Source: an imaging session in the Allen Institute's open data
# A restless noradrenaline input and a late-firing neuron in mouse motor cortex

Thin axons from the brainstem wind between the neurons of motor cortex and supply them with noradrenaline. In this session the axons and the neurons were recorded together while a mouse earned water with the activity of one cortical cell. A natural expectation is that the axons would keep quiet and then announce each success. Instead they pulsed in near unison about every two seconds for half an hour, whether the mouse was winning, failing or just waiting. Around a reward they rose before the water came, as the mouse began to lick at the approaching spout.

The cortical cell held a second surprise. It belonged to a group that already fired together before the task began, and it fired hardest after the reward had been secured. The mouse's rising and falling success owed much to the gap between the cell's resting brightness and its threshold, which is not neural activity at all.

## The circuit and the task

The locus coeruleus is a small brainstem nucleus and the main source of cortical noradrenaline. Other work shows that its cortical axons follow arousal and movement across wide areas (Collins and colleagues, eLife, 2023). They also signal mismatches between expected and actual sensation and can promote plasticity (Jordan and Keller, eLife, 2023). In a choice task, its cortex-projecting neurons carry reward prediction errors, the difference between the reward received and the reward expected (Su and colleagues, Nature, 2026). This input is therefore a candidate teacher for motor cortex.

The mouse was a six-month-old, water-restricted female. A red calcium indicator labelled cortical neurons, presumably mostly excitatory ones, and a green indicator had been targeted to the axons of locus coeruleus noradrenaline cells. The field was half a millimetre wide and 197 µm deep, in layer 2/3 of primary motor cortex, and held 292 identified neurons. The axon signal pools many stretches of fibre. It reports their calcium, which is one step removed from noradrenaline release.

One cell, the conditioned neuron, controlled a motorised water spout. Each trial began with the spout being sent to its far position and a tone. Whenever the neuron's brightness exceeded a threshold, the spout advanced. If it arrived within ten seconds, a lick released water, and the next trial waited for the neuron to quieten. The mouse succeeded on 82 of 141 trials. In this task mice typically improve within tens of trials, with changes concentrated in the conditioned neuron and a few others (Daie and colleagues, bioRxiv preprint, 2026). How practised this mouse was is not recorded. All measurements below come from this one session.

## The axons pulse together and never rest for long

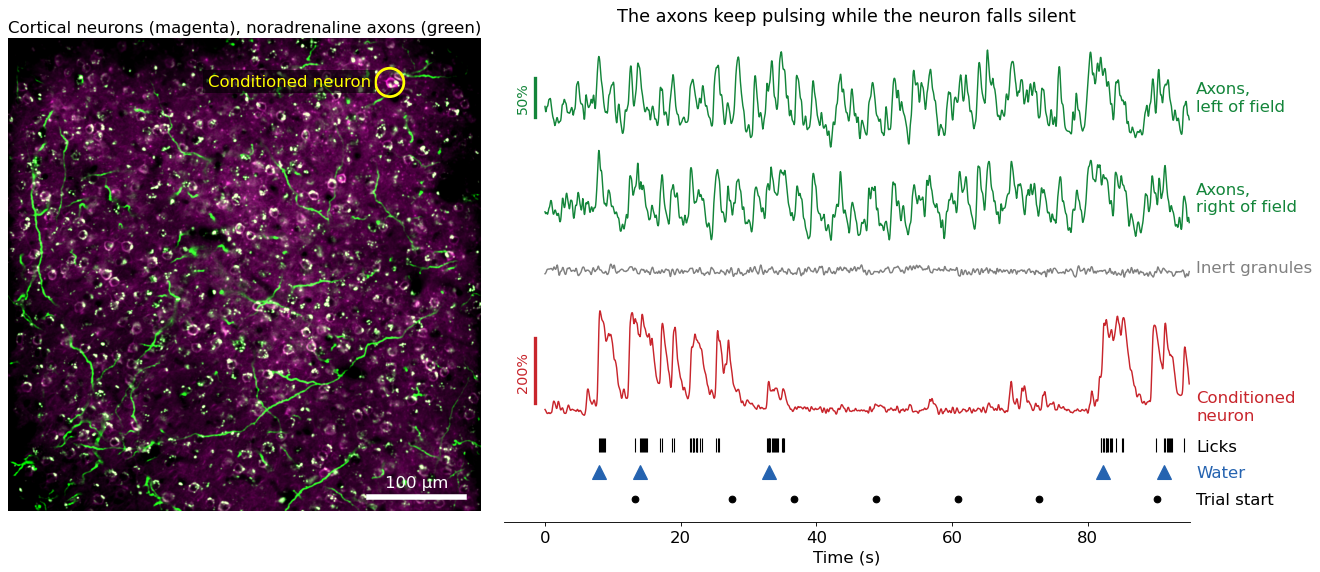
The axons produced 776 pulses, or 26 a minute, counting every rise of at least 20% of their mean brightness. A typical pulse rose by 48% and lasted 0.8 seconds at half height. The median interval was 2.1 seconds and the longest in the whole session was 5.4 seconds. The pulses had no fixed rhythm.

They needed no task event. In six minutes' worth of moments clear of licks, spout steps and trial boundaries, the axons still pulsed 26 times a minute, at the same size though from a lower floor. Only 21% of pulses fell within two seconds of a reward, and those windows made up 19% of the session. Around rewards the axons climbed higher and stayed high for longer, but hardly pulsed more often.

The fibres acted largely as one. Axons on the left and right of the field correlated at 0.89, where 1 would mean identical time courses. The 16 best-measured stretches correlated in pairs at a median of 0.78 after allowing for measurement noise. Their agreement did not weaken with distance, out to about 600 µm. Tissue moving through the focus is an unlikely cause: inert fluorescent granules in the same images fluctuated by 3%, against 24% for the axons.

The probable mechanism is shared drive to locus coeruleus neurons, and some of these stretches may also be branches of one cell. Either way, neurons across this patch of cortex lie among fibres carrying much the same message. At this scale the input could tell them when something matters, but it seems poorly suited to singling out one cell.

## The axons follow action more closely than outcome

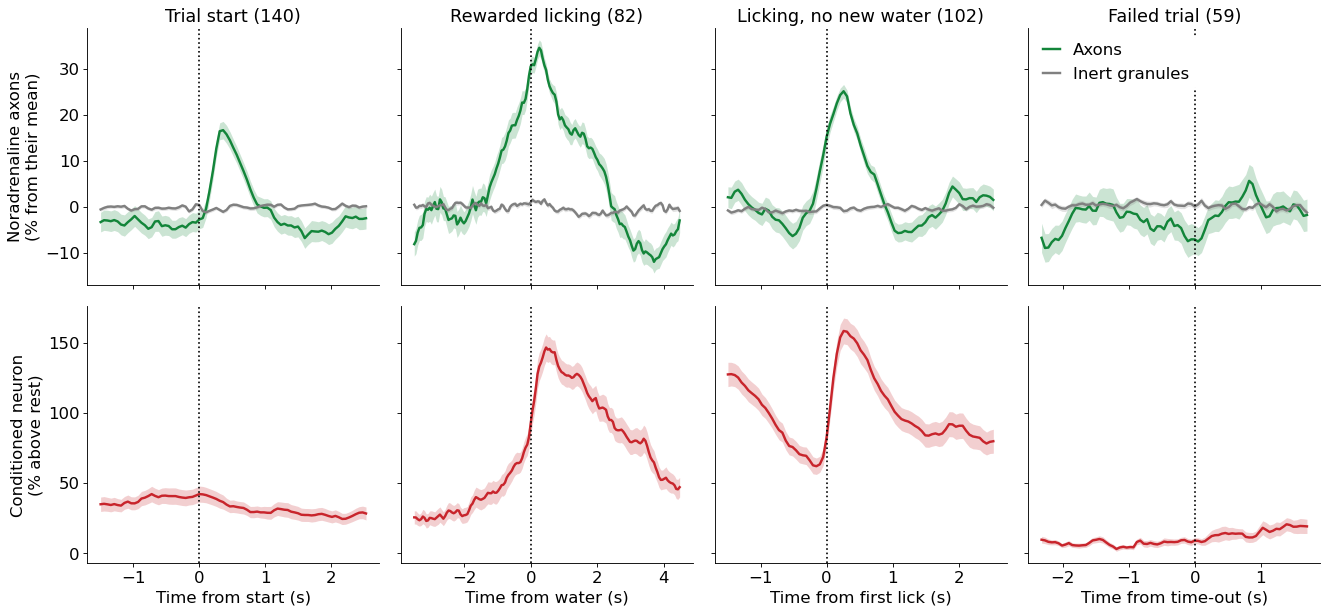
The figure shows averages with their standard errors. The axons began to climb more than a second before water was delivered and were halfway to their peak about 0.6 seconds before it. In the second after delivery they stood 31% above their earlier level. They rose on 77 of the 82 rewards, and all 16 stretches took part. About three seconds later they sagged slightly below baseline.

The early climb came with early licking. On 58 successes the tongue was already touching the spout in the last second of its approach, and the axons then stood 20% above their mean. On the other 24 they stood at 1%. In six trials the mouse waited 0.8 seconds or more after arrival before licking. In five of them the axons stayed at or below their mean when the spout arrived, and were high once the mouse licked.

Fresh water was not required. In 102 licking bouts that brought none, most of them following a reward, the axons reached 20% above their mean in the first half second, compared with 32% for rewarded bouts. The number of licks did not explain the gap, since long unrewarded bouts also reached only 20%. Water, or the stronger movement accompanying it, added something.

Recent fortune made little difference. After water, the axons stood 24% above their mean whether the previous trial had succeeded or failed. They did not dip when a trial timed out (a change of 3 ± 3%). One observation points the other way: the climb before water was higher after a failure, 27% against 15%. That difference was no longer reliable once time in the session, movement and the neuron's own activity were allowed for.

The best behavioural predictor of the axons was the tiny displacement of the brain, usually under a micrometre, which serves here as a sign that the body is moving. It predicted 40% of their variance in held-out stretches of the session, whereas licks and task events together predicted 18%. Movement ran about 0.2 seconds ahead of the axon signal.

The likeliest reading is that the locus coeruleus is recruited whenever the animal rouses itself to act. This does not exclude prediction errors. Water was certain once the spout arrived and time-outs had no cue of their own, so the task offered few sharp surprises.

## The start of a trial reaches the axons but barely stirs the cortex

The axons answered the start of a trial with a brief 18% rise. It began about 0.15 seconds after the spout was commanded back and peaked at about 0.3 seconds. The tone came at 0.18 seconds, so the sound or feel of the motor may have started the response. The brain twitched at the same moment, as if the mouse flinched, and that movement predicted nearly half of the rise. The response did not measurably wear off over 140 trials, and it was no larger before successes (16%) than before failures (21%).

Only 19 of the 292 neurons were excited at that moment, and seven were suppressed. The conditioned neuron did not respond. Across the session, 59% of its large transients began with or just after an axon pulse, against 31% by chance. Yet only 23% of pulses were followed by such a transient, against 11% by chance.

A pulse in the axons is therefore not enough to set this circuit off. That fits the usual view of noradrenaline as a modulator, which alters how neurons respond to other inputs. The drive that actually fires them probably comes from the thalamus or from other cortex.

## Licking for water excites a third of the neurons and quiets almost as many

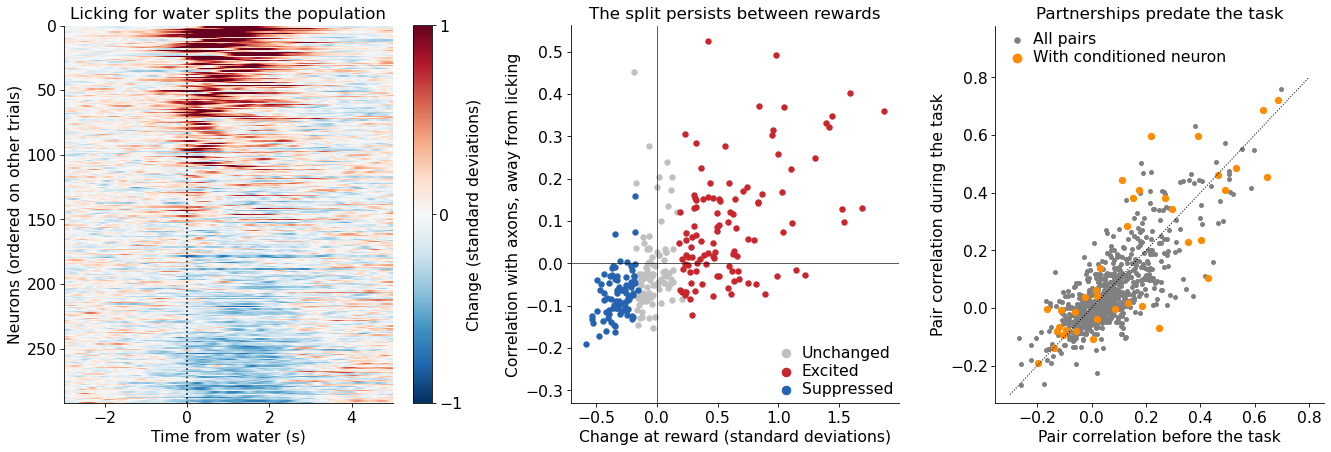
Most neurons were sparsely active. The median cell produced 2.4 clear calcium transients a minute, each about 0.6 seconds wide, although single spikes would often have been missed. The busiest tenth of the cells supplied 30% of all transients.

In the two seconds after water, 108 neurons (37%) were excited and 88 (30%) were suppressed, judged against randomly shifted reward times. Every cell classed on half of the rewards kept its sign on the other half. On those held-out rewards, excited cells went from 3.6 to 11.4 transients a minute. Suppressed cells went from 3.0 to 0.4, so they were nearly switched off. Even so, only about 15% of neurons produced a clear transient at a typical reward, compared with 9% in an equally long window a few seconds earlier.

The excited cells took turns. Most peaked between 0.2 and 1.8 seconds after the water, in an order that repeated across separate trials (rank correlation 0.77). Excited and suppressed cells were intermingled: a cell's nearest neighbour shared its class 35% of the time, against 34% by chance.

The exact counts are less certain than the split. Suppressed cells fell to 63 with no correction for the glow of surrounding tissue. Discounting what varied with brain displacement left 54 suppressed and about 80 excited. The suppressed cells' inert green fluorescence dipped by 3%, against 2% in unresponsive cells, so a shift of focus may add to their dimming, but it could hardly erase their transients.

The same division appeared between rewards. Well away from any licking, cells that reward excited tended to rise with the axons, and cells that reward suppressed tended to fall. Across neurons the two properties correlated at 0.64. Together the neurons predicted 57% of the axons' variance in held-out data. Much of this link was shared with behaviour, since allowing for licks, task events and motion cut the typical cell's correlation with the axons from 0.10 to 0.04 in size.

The circuit seems to swing between a resting set of neurons and an acting set, with an especially large swing when water is collected. Local inhibition recruited by the acting set is a plausible cause of the silencing. Noradrenaline may contribute, but a common command to brainstem and cortex would give the same picture.

## The conditioned neuron's partners were in place before the task

The average pair of neurons was almost uncorrelated, at 0.01. The conditioned neuron, in contrast, correlated above 0.3 with 32 cells and above 0.5 with five. Those five lay 176 to 467 µm away, too far for their light to have mixed with its own.

Thirty-eight neurons picked by the experimenter were also followed for about four minutes before the task, when no rewards were given. The conditioned neuron was already bursting then, at 5.9 transients a minute compared with 7.5 during the task, and its largest bursts came together with its later partners. Largely because of those few joint bursts, the pattern of correlations among all 703 pairs matched the pattern during the task at 0.79, as the right panel above shows. Shuffling cell identities never gave more than 0.37. For the conditioned neuron's own partnerships the match was 0.82.

The task thus drew on an existing ensemble, probably bound by shared input or by mutual connections, and perhaps shaped by earlier training. A reasonable guess is that the ensemble accompanies a familiar movement of the mouth or forelimbs, and that the spout was in effect wired to that movement.

## The conditioned neuron fires hardest once the water has come

The conditioned neuron had the largest reward response of all 292 cells, an increase of 96% of its resting brightness. It began to rise before the spout arrived, as the task demands, at about the same time as the axons. But it reached half of its peak only at water delivery, 0.65 seconds after the axons reached half of theirs, and peaked half a second later still. That gap mostly reflects the size of its late burst. From moment to moment the axons led by only about 0.16 seconds, which the different speeds of the two indicators could account for.

The periods in which the neuron could move the spout filled 59% of the session but held only 14% of its activity above rest. The periods between arrival and the next trial filled 33% and held 83%. The rules alone can do this to a bursty cell, because strong activity ends the first period and prolongs the second. Played backwards through the same rules, the neuron's recording still put 80% in the second.

Better evidence comes from 28 successes in which the neuron was nearly quiet during the last second of the approach. On 26 of them it burst within two seconds of the water, against a fifth of equally quiet moments overall. After 12 of the 82 rewards it kept bursting and held up the next trial by more than five seconds, once by 29.

Those late bursts came with renewed licking. Across 85 such bouts the neuron jumped by an average of 93% of its resting brightness. It may not be simply a tongue cell, however. It rose by only 27% in 60 bouts begun before the spout had arrived, although those bouts are a biased sample, since a burst would have brought the spout in.

The probable arrangement is a loop. A little activity brings the spout closer, the approaching spout prompts the mouse to act, and acting drives the neuron much harder. The neuron's firing is then as much a consequence of collecting water as a cause of it.

## Success tracked a fading signal, with only a hint of learning

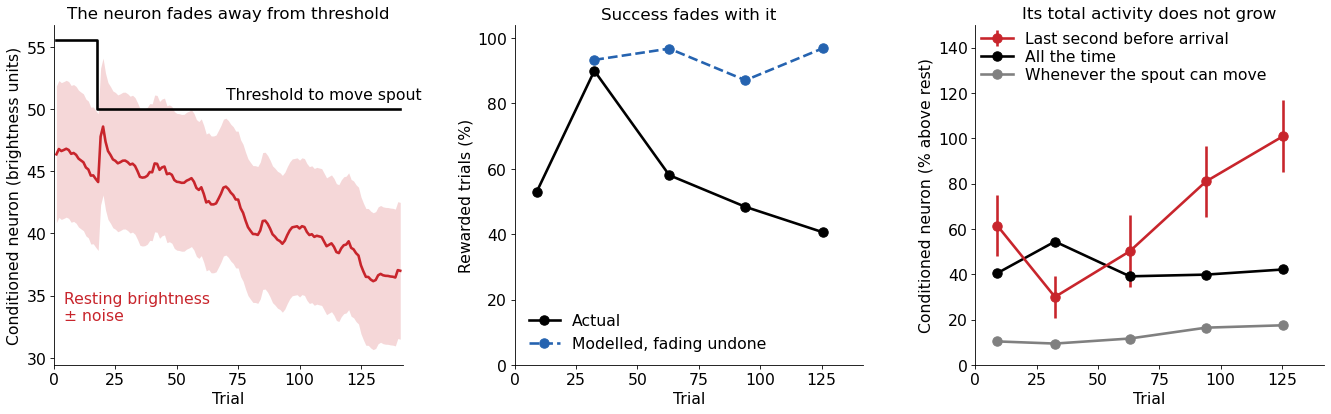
The mouse won 53% of the first 17 trials and 90% of the next 30, which looks like rapid learning. But the threshold was lowered by 10% at about trial 18, and the neuron's mean activity while it could move the spout stayed at about 10% above rest. With the new threshold, the resting neuron crossed the line in a fifth of all images. Noise and small fluctuations around rest supplied roughly half of the estimated drive to the spout.

Meanwhile the whole field was fading. The median neuron lost 25% of its resting brightness and the inert granules lost 24%, which points to bleaching or an optical cause. The conditioned neuron sank by 18% while the threshold stayed fixed, and success fell to 41% in the last 32 trials. A fitted model of the spout, which reproduces 94% of the actual outcomes, suggests that without fading the mouse would have won 58 of the last 63 trials instead of 28. Other assumptions give between 43 and 63. The mouse still seemed keen, licking within about 0.14 seconds of the spout's arrival.

Fading can also imitate learning, because a dimmer cell must fire harder and longer to bring the spout in. The neuron's activity in the last second before arrival more than tripled, from 30% above rest in the easy period to 101% at the end, but it was already 62% under the first, higher threshold. Its mean activity while it could move the spout rose from 10% to about 17%. Yet the same recording, replayed through the task's rules at the early and the late brightness, gave 9% and 17%. The neuron's overall activity was 41% above rest at the start, 54% in the easy period and 42% at the end.

One change escapes this bias. The first burst of a trial came more readily after trial 47, at 3.6 per minute of waiting against 1.5 earlier. This rests on only 44 bursts, and was unreliable without the opening two seconds of each trial, when activity can carry over from the last reward. The neuron may have been shifting a little of its activity into the useful period, but the session does not establish learning.

## What this suggests about the circuit

In this mouse, noradrenaline axons delivered a frequent, shared, movement-linked signal to a cortex whose neurons were sorted into those that join in and those that fall quiet. The axons were high when the conditioned ensemble fired for water, so they were well timed to support plasticity. They also pulsed hundreds of times when nothing was won. If they help to teach this circuit, a fair guess is that they mark moments of action, while local activity determines which synapses are eligible to change. Testing that would require silencing the axons, and measuring the face and limbs, which could not be done here.

